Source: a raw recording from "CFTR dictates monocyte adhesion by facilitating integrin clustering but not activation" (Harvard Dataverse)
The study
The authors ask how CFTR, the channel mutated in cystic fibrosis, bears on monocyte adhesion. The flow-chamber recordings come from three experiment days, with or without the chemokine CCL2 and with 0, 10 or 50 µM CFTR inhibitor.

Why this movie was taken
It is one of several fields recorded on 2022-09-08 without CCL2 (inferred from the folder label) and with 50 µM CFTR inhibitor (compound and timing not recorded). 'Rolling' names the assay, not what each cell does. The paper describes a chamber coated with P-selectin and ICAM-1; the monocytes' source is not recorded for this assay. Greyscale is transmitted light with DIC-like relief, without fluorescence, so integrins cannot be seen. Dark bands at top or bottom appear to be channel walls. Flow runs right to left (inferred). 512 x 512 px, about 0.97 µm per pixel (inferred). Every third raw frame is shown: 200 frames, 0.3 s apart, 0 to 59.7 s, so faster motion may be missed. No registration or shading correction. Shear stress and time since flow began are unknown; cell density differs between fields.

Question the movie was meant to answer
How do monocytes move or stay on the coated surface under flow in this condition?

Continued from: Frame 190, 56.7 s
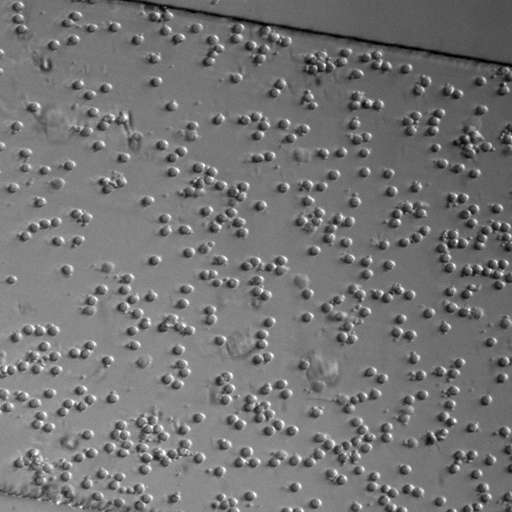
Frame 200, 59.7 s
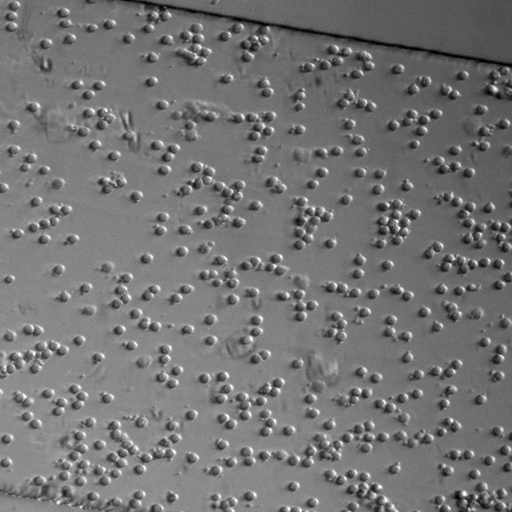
Most monocytes are still rolling at the end, and some fail and rebind in groups while a minority holds. A clump near the upstream edge gives way by 57.3 s, travelling roughly 115 µm before braking by 57.6 s. It then moves about 80-90 µm more by 58.8 s, slows, and spreads into a smear ahead of lagging cells by 59.7 s, probably as the weakest P-selectin bonds fail again. It leaves a blurred, unmoved patch beside its origin, perhaps a flattened cell that held it up, and passes another blurred cell without displacing it.

Elsewhere, several cells slide about 30 µm, lodge beside a stationary blurred cell by 58.2 s and barely move afterwards, so a firm neighbour can help stop cells.

The mid-field pair and chain core still hold, and they are not alone: about 50 cells scattered over the field, roughly one in seven of those present at the start, sit where they did a minute ago. Attached cells meanwhile increase by about a fifth, so arrivals outpace losses. Unstable rolling thus coexists with minute-long adhesion without added CCL2, but this field alone cannot attribute either to CFTR inhibition, nor the hold to integrin.

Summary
Monocytes under flow here behave as a mostly rolling population with a firmly held minority. In other work, PSGL-1 bonds with P-selectin break and re-form to allow rolling, while activated β2 integrins on ICAM-1 give firm arrest. In neutrophils, P-selectin alone can trigger that activation within a minute or two, without chemokine (PMC9692129). No bond is visible here, so these are interpretations.

Throughout, moving cells crept downstream at a median near 2 µm/s (middle half about 1-3 µm/s). From about 3.6 s, groups packed, slipped tens of µm within a second or so, then slowed or jammed against slower cells. This continued throughout: packs split at 13.2-15.9 s and 42.9-44.4 s, and a clump overran slower cells at 26.1-28.2 s. Uneven bond numbers, with drag and collisions, probably made weaker cells fail together. Some groups disappeared, as at 29.7-30.0 s, or left the field, as at 38.7-39.6 s. Even so, attached cells rose from roughly 385 to 465.

A mid-field pair and the core of a nearby chain kept their places relative to fixed debris until 59.7 s. So did about 50 cells in all, roughly one in seven of those present at the start, scattered over the field.

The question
This movie answers the question partly. In this field, with 50 µM CFTR inhibitor and apparently no CCL2, most monocytes roll unevenly, many slip in groups and are recaptured, some are lost, and a minority holds for a minute. Rolling is clear from 0 to 2.7 s. Group slipping shows well at 26.1-28.2 s and 42.9-44.4 s, and the held pair and chain core can be compared at 12.6, 28.2, 45.0 and 59.7 s.

It cannot by itself say whether CFTR inhibition changes any of this. Two fields from the same day without inhibitor also show rolling and a minute-long held minority, and one clearly shows group slips. Positions held for a minute were 9% and 19% of starting cells there, against about 15-25% in this and two other inhibitor fields, and moving medians overlap (about 1.8-2.5 and 1.7-2.9 µm/s). These few fields differ in density, so they show no clear effect and do not exclude one. Shear stress and time since flow began are unknown. Integrin adhesion cannot be identified, and fast slips may hide identity changes between frames.

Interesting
1. Monocytes often slip as groups (13.2-15.9, 42.9-44.4, 57.3-59.7 s). Load passed between neighbours could make bonds fail collectively. I am confident of the behaviour, less so of the mechanism. Test: vary cell density at fixed shear, track at higher frame rate and compare slips of single and grouped cells.

2. Several blurred, probably flattened cells stay attached for the whole minute, and rolling neighbours sometimes stop beside them (39.9, 50.7, 58.2 s) or pass without dislodging them. They may be spread monocytes acting as anchors, though some could be debris. Confidence is high that they persist, moderate for their identity. Test: label membrane and viability, image contact area by interference reflection, and block β2 integrin.

3. Some monocytes carry small bumps or particles, clearer once focus changes (12.6 s onward). These could be blebs or platelets, and platelets could bridge cells through P-selectin. Confidence is low. Test: stain for CD41, deplete platelets, and see whether clumping falls.

